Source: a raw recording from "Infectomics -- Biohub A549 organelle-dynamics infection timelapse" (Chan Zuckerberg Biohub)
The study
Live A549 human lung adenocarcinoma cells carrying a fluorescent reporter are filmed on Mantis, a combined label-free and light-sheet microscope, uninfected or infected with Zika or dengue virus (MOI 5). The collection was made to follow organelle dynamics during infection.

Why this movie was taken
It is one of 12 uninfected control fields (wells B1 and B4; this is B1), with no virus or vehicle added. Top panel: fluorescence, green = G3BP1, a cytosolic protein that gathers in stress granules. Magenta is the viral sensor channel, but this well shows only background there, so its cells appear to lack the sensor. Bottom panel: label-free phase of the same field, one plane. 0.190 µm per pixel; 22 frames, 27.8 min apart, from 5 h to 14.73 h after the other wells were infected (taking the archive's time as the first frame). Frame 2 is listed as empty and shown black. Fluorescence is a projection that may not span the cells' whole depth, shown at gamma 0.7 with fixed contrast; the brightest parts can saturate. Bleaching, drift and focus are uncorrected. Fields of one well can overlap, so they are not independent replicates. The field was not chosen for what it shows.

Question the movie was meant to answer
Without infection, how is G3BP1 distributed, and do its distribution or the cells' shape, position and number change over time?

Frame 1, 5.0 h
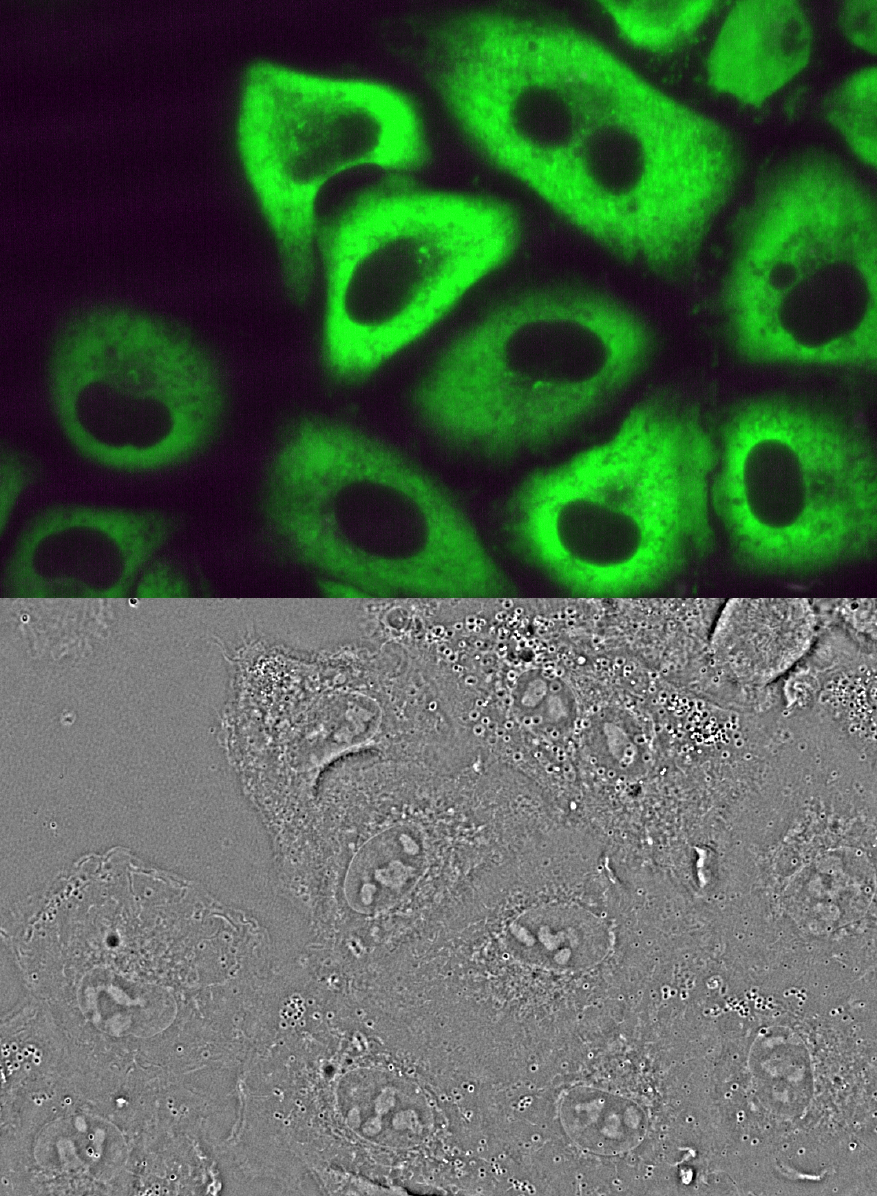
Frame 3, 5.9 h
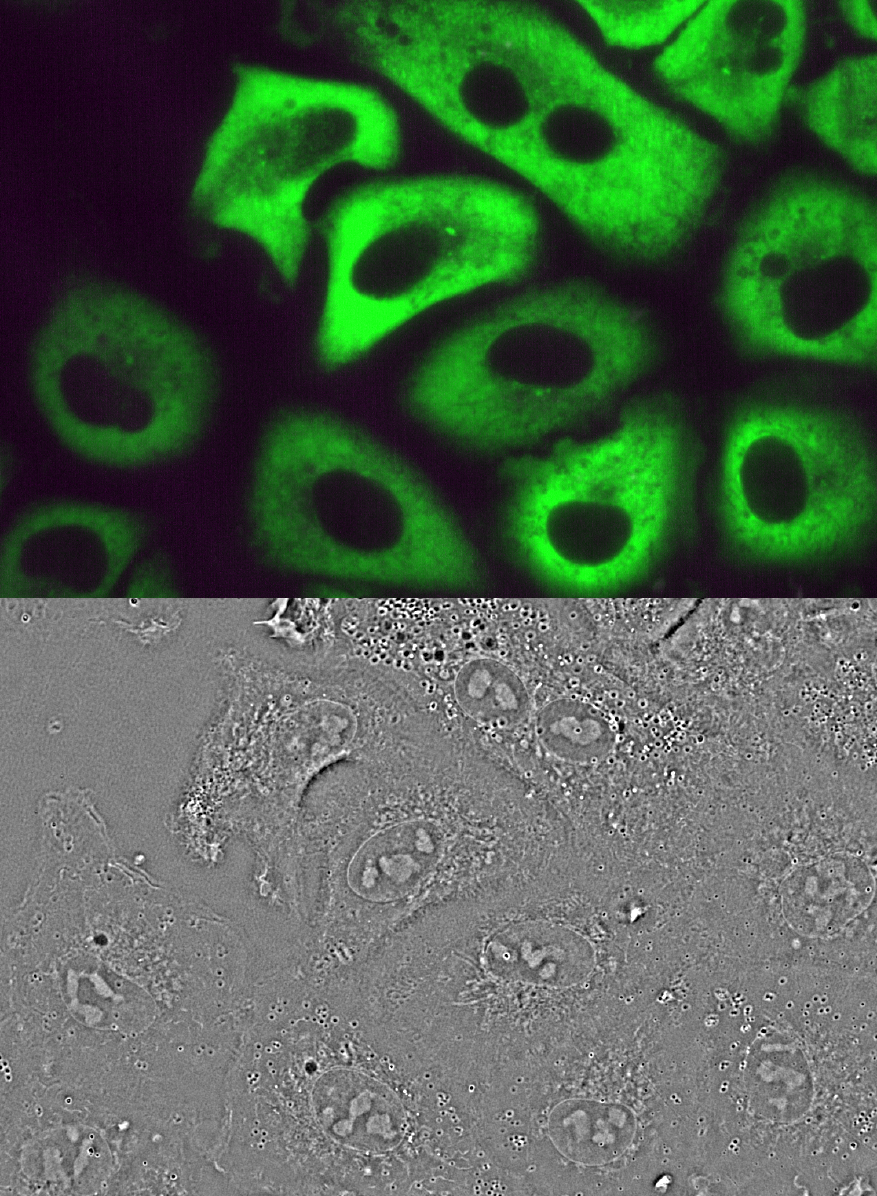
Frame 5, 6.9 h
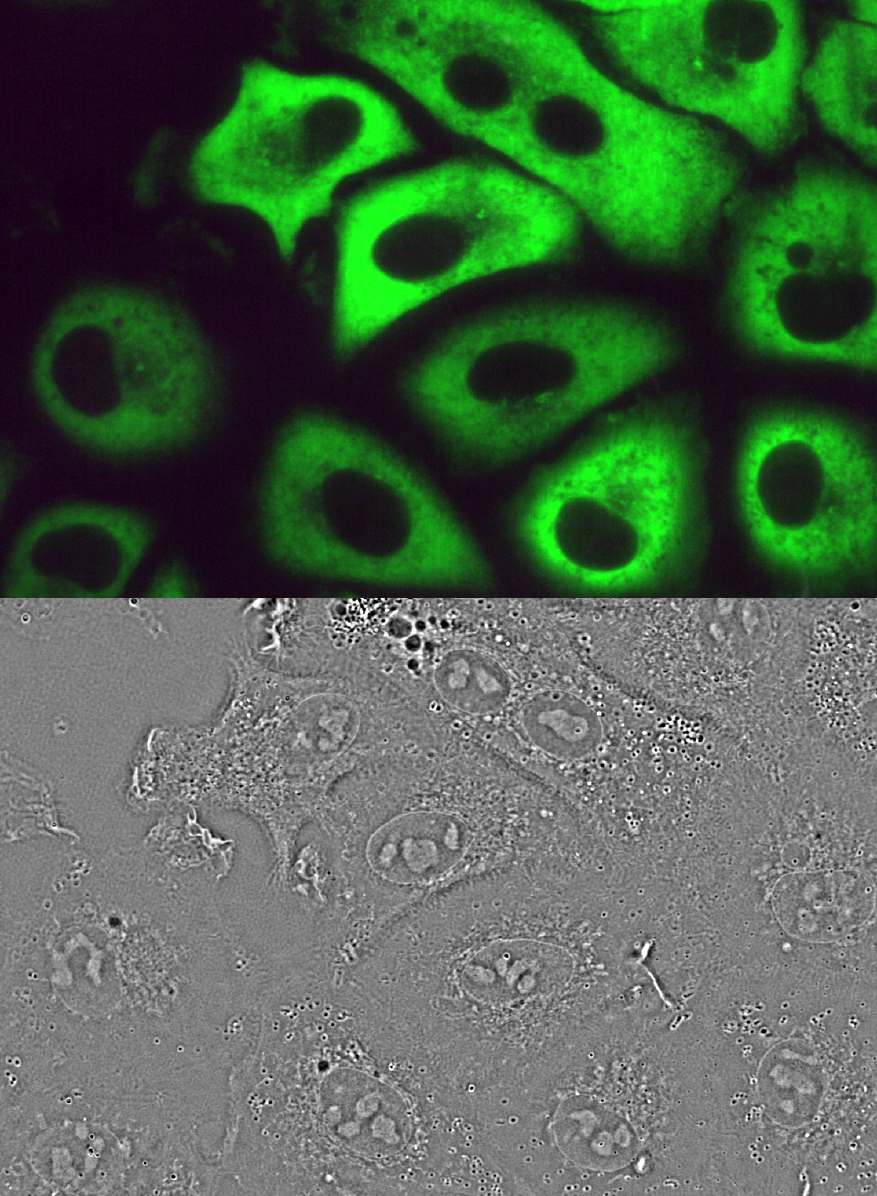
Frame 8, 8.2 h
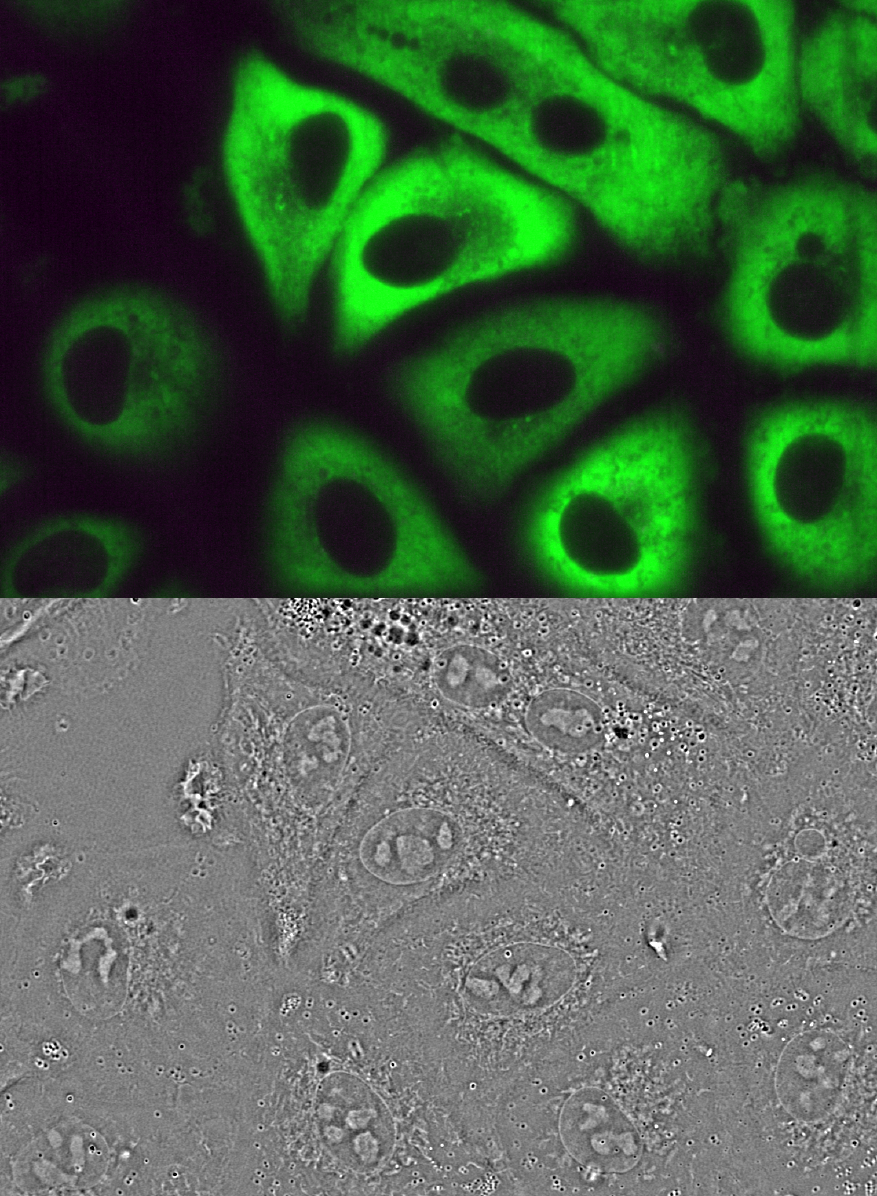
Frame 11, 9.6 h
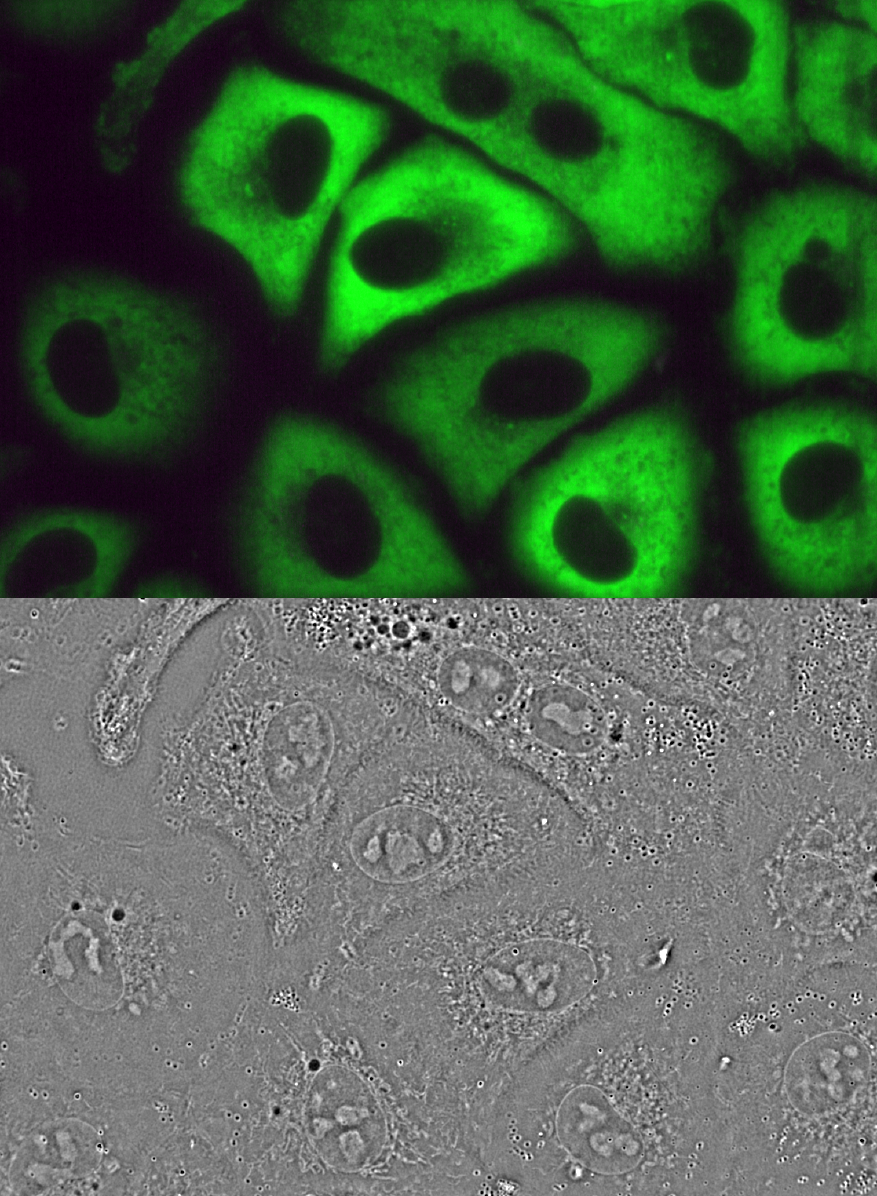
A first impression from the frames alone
A round G3BP1-excluding body beside the nucleus is lost at mitosis, and a daughter then forms a deeply lobed nucleus. Seen: a round body with a thin phase rim sits beside the parent nucleus until 9.6 h. The rounded cell at 10.1–10.6 h shows no matching sharp dark sphere, only a faint central patch. From 13.8 h one daughter's nucleus is clover-shaped around a G3BP1-filled cleft. Inference: a 5–6 µm vacuole should keep excluding cytosol through mitosis, whereas a micronucleus would lose its envelope, so the disappearance mildly favours a micronucleus. Known: micronuclear chromosomes often missegregate at the next division. The link to lobing is speculative, and the projection could miss the body.

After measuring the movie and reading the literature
Likely micronucleus lost at division; lobing link unproven
In one uninfected lung cancer cell, a small round body that looks like a tiny second nucleus is no longer seen once the cell divides, and both daughters then get lobed nuclei, but some cells without such a body also have lobed daughters, so one example cannot show that the two are connected.

What could not be tested comes first. No channel marks DNA or the nuclear envelope, raw z-planes were not available, and only one body-bearing division could be followed to lobed daughters. So the body's identity, and any causal link to lobing, are inferences.

Seen: the cell on the right border carries beside its nucleus a round body about 6 µm wide that keeps out G3BP1 nearly as well as the nucleus (0.10-0.18 of cytosol), with a thin closed phase rim like the nuclear envelope. It lasts from frame 1 to 11. At frames 12-13 the cell is rounded and no such hole is found (best score 0.73 and 0.78, against 0.26-0.30 before). The projection could produce this: a full-contrast test hole was found, but one diluted by a thick cell was not reliably separated.

A micronucleus or mini-nucleus fits best. In the same well, a second nucleus with nucleoli likewise vanishes with the main nuclear boundary at mitosis. Against this reading, the border body lacks an obvious nucleolus and is slightly darker in phase, so a vacuole or a nuclear bud remains possible.

Both daughters become lobed. The lower-left nucleus is indented by frame 16, bilobed by frame 20 and three-lobed in frames 21-22; its sister, cut by the border and not mentioned by the first reader, is lobed from frames 16-18. Projection alone is unlikely to explain shapes visible in both channels.

Is lobing special to this division? Among selected interior divisions of parents without a visible body, 3 of 11 gave sharply notched or lobed nuclei, 4 of 21 scorable daughters: one daughter each in field_B_1_000000 and field_B_4_000001, and both in field_B_1_001000. So the body is not required. Yet lobing is the minority outcome, only 1 of those 11 had both sisters sharply lobed, and none matched the three deep lobes here. One of one against 3 of 11 cannot decide. The first reader's refuting condition, equally common lobing, was therefore not met, but neither was a link shown. Scoring was by eye and unblinded, some follow-up was short, and three of the 11 divisions are from a dengue-exposed well.

The dataset record describes none of this and has no paper. Micronuclei have been traced directly through their next mitosis, with 71% kept and 29% reincorporated (PMC6051344; see also PMC7502055), and lobed nuclei at G1 are described after YB-1 knockdown (PMC4350100). What is left is one unlabelled example of a known kind. A nuclear marker, z-stacks at mitosis and blinded scoring of many body-bearing and body-free divisions would settle it.

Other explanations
Vacuole or other non-nuclear body (about 15%): would explain the exclusion, rim, missing nucleolus and darker interior; its loss at mitosis speaks against it only if the projection covered it.
Nuclear bud or lobe joined out of plane (about 10%): it touches the nucleus in frames 1, 10 and 11; against, a cytosol gap in frames 5-9.
Missegregated micronuclear chromosomes contributing to the lobing (about 30%): both sisters lobed and unusually deep lobes fit a division defect; against, chromosomes unseen, and lobing also follows body-free divisions. One parent with a bilobed or double-looking nucleus just before mitosis (field_B_4_002001, frame 15; left out of the 11) gave 0 of 2 lobed daughters.
Some other division-linked or cell-shape cause of lobing, such as microtubules at mitotic exit: possible, untested.
Artefact of focus or saturation for the body and lobes (<5%): each is seen in both channels over several frames.

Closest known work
PMC6051344 (opened, passages), nearest: photo-switched micronuclei traced through the next mitosis; 71% of divisions keep a micronucleus in a daughter, 29% reincorporate, 77.3% of the chromatids misalign. Same: fate at next division. Differs: DNA marked; daughter nuclear shape not found in the passages read.
PMC7502055 (opened, passages): HeLa-H2B-GFP micronuclei; most persist, 10-20% reincorporate, usually no direct tracking during mitosis. Differs: DNA label, etoposide with untreated controls.
PMC4350100 (opened, passages): lobulated nuclei at G1 after YB-1 knockdown, linked to non-centrosomal microtubules at mitotic exit; it says such nuclei are hardly seen except in aged or certain highly mobile cells, including cancer cells. Differs: knockdown, no micronucleus.
Abstracts only: PMC6505630 and PMC12129451, PMC6679434 and PMC9968706.
Left as new: only one unlabelled A549 example with both daughters lobed, which does not establish a link.

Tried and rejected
Fixed-threshold holes merged body and nucleus; radial profiles used instead. Automatic tracking of daughters was unstable. Only inspected outlines are used; several failed, leaked or were truncated, and even the field_B_1_000000 outline includes a small dark perinuclear spur that lowers its solidity, as the body daughter's also does at frame 20, so solidity is only a rough guide. Sister solidity (0.936) is unusable because the nucleus is cut. The earlier view that lobing is simply ordinary was weakened after counting divisions. That count omits border divisions and the ambiguous field_B_4_002001 parent; several divisions (field_B_4_000001 C, main lower pair) have short follow-up, so late lobing may be missed. Bean-shaped or shallowly indented nuclei, including both daughters of field_C_2_001000 B, were not counted; a looser rule would raise the rate. That field is dengue-exposed and contributes 3 of the 11 divisions, none scored lobed. Without it the count is 3 of 8.

